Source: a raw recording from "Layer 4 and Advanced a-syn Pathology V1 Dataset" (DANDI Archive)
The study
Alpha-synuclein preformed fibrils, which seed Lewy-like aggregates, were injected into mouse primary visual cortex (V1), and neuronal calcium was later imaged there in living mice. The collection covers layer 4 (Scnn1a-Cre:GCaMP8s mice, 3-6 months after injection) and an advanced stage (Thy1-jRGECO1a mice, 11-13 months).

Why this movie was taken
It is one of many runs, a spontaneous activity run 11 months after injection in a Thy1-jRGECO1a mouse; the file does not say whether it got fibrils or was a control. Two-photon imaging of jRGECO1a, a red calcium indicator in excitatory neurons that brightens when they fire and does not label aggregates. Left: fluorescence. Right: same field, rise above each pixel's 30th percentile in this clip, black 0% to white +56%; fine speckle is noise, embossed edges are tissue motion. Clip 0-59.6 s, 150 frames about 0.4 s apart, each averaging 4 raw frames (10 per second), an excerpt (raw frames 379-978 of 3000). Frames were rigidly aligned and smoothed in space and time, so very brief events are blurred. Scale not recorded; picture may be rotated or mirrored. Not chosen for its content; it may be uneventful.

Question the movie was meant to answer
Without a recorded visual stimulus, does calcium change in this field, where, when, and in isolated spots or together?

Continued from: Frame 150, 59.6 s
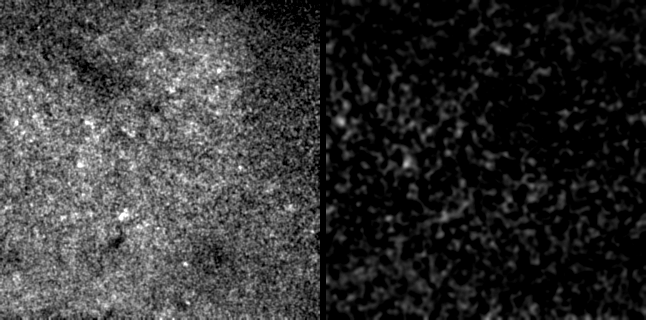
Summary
Cortical excitatory neurons keep firing without a recorded stimulus. Each burst lets in calcium, which jRGECO1a reports until pumps clear it. The field holds many small cell bodies, seen as rings around unlabelled nuclei, packed in neuropil. Most active elements are about the size of these cell bodies; a few are thin and may be dendrite segments.

For much of the minute activity was sparse and staggered. One element built up to 17.6 s and was near baseline by 18.4 s; a central pair stayed raised for three to five seconds from about 30 s with different peaks; a side body held from about 43.6 to 48.4 s, then faded in steps. Near-silence fell at 10.0, 38.8-40.8, 50.4 and 56.0 s.

Five times the neuropil lifted across the whole field within about a second: by about 12% at 6.8 s, 10% at 26.4-26.8 s, 19% at 42.8 s, 16% at 46.0 s and 8% at 53.2 s, each draining over a second or so. During the first three the tissue moved to much the same displaced plane each time, and 42-65% of the elements lit in one lift also lit in another, in a broadly similar order. At 46.0 s the tissue shifted far less, and at 53.2 s it had almost returned when the neuropil peaked.

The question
Yes, calcium changes without a recorded stimulus, mostly in scattered single elements at different times. The best evidence comes from periods when the tissue was in its resting pattern: 15.2-18.4 s, 30.0-34.8 s and 36.8-38.8 s. One central element rose near 2, 30-35, 51 and 54 s, and one beside the vessel hole near 37.6, 45.2 and 54.4 s.

Whether elements also activate together is only partly answered. The elements that appear with the first three lifts are largely explained by a returning focus shift, so their staggered peaks are not evidence of firing. The neuropil lifts do not scale with that shift: the one at 46.0 s is the second strongest with little movement. That favours shared neuropil calcium, most clearly at 46.0 and 53.2 s, without proving it, since nothing calcium-insensitive was imaged. Treatment is unknown, so nothing here can be attributed to alpha-synuclein.

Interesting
1. Close neighbours followed different courses, as in the central pair (30.0-34.8 s, one member firing again at 34.8 s) and the two central elements at 46.0-47.6 s. This probably means separate neurons. Moderately sure; fast volumetric imaging with a calcium-insensitive second fluorophore would separate firing from focus.

2. Neuropil lifts and movement usually came together, but not in proportion. In a run from the same mouse labelled as drifting gratings, lifts of about 4-7% recur every 4 s with almost no change in tissue texture, so its neuropil can lift without movement. Arousal may drive both here: in other mice it first depolarises V1 and then hyperpolarises it (PMC5883328), and 28% of excitatory cells respond to locomotion in darkness against 47% during visual stimulation (PMC5030095). Recording running and pupil size, with depth tracked from dye-filled vessels as in PMC7318612, would test it.

3. The body beside the lower shadow keeps a bright, thin core throughout, yet it rose strongly from about 1.2 to 5.5 s and more weakly near 33 and 51 s, so it is not simply a steady spot. It may be an active neuron with indicator stored in lysosomes, as reported for Thy1-jRGECO1a lines (PMC6181368), or with age-related lipofuscin. The rise is clear, the identity of the core a guess. Emission spectra and histology could settle it.

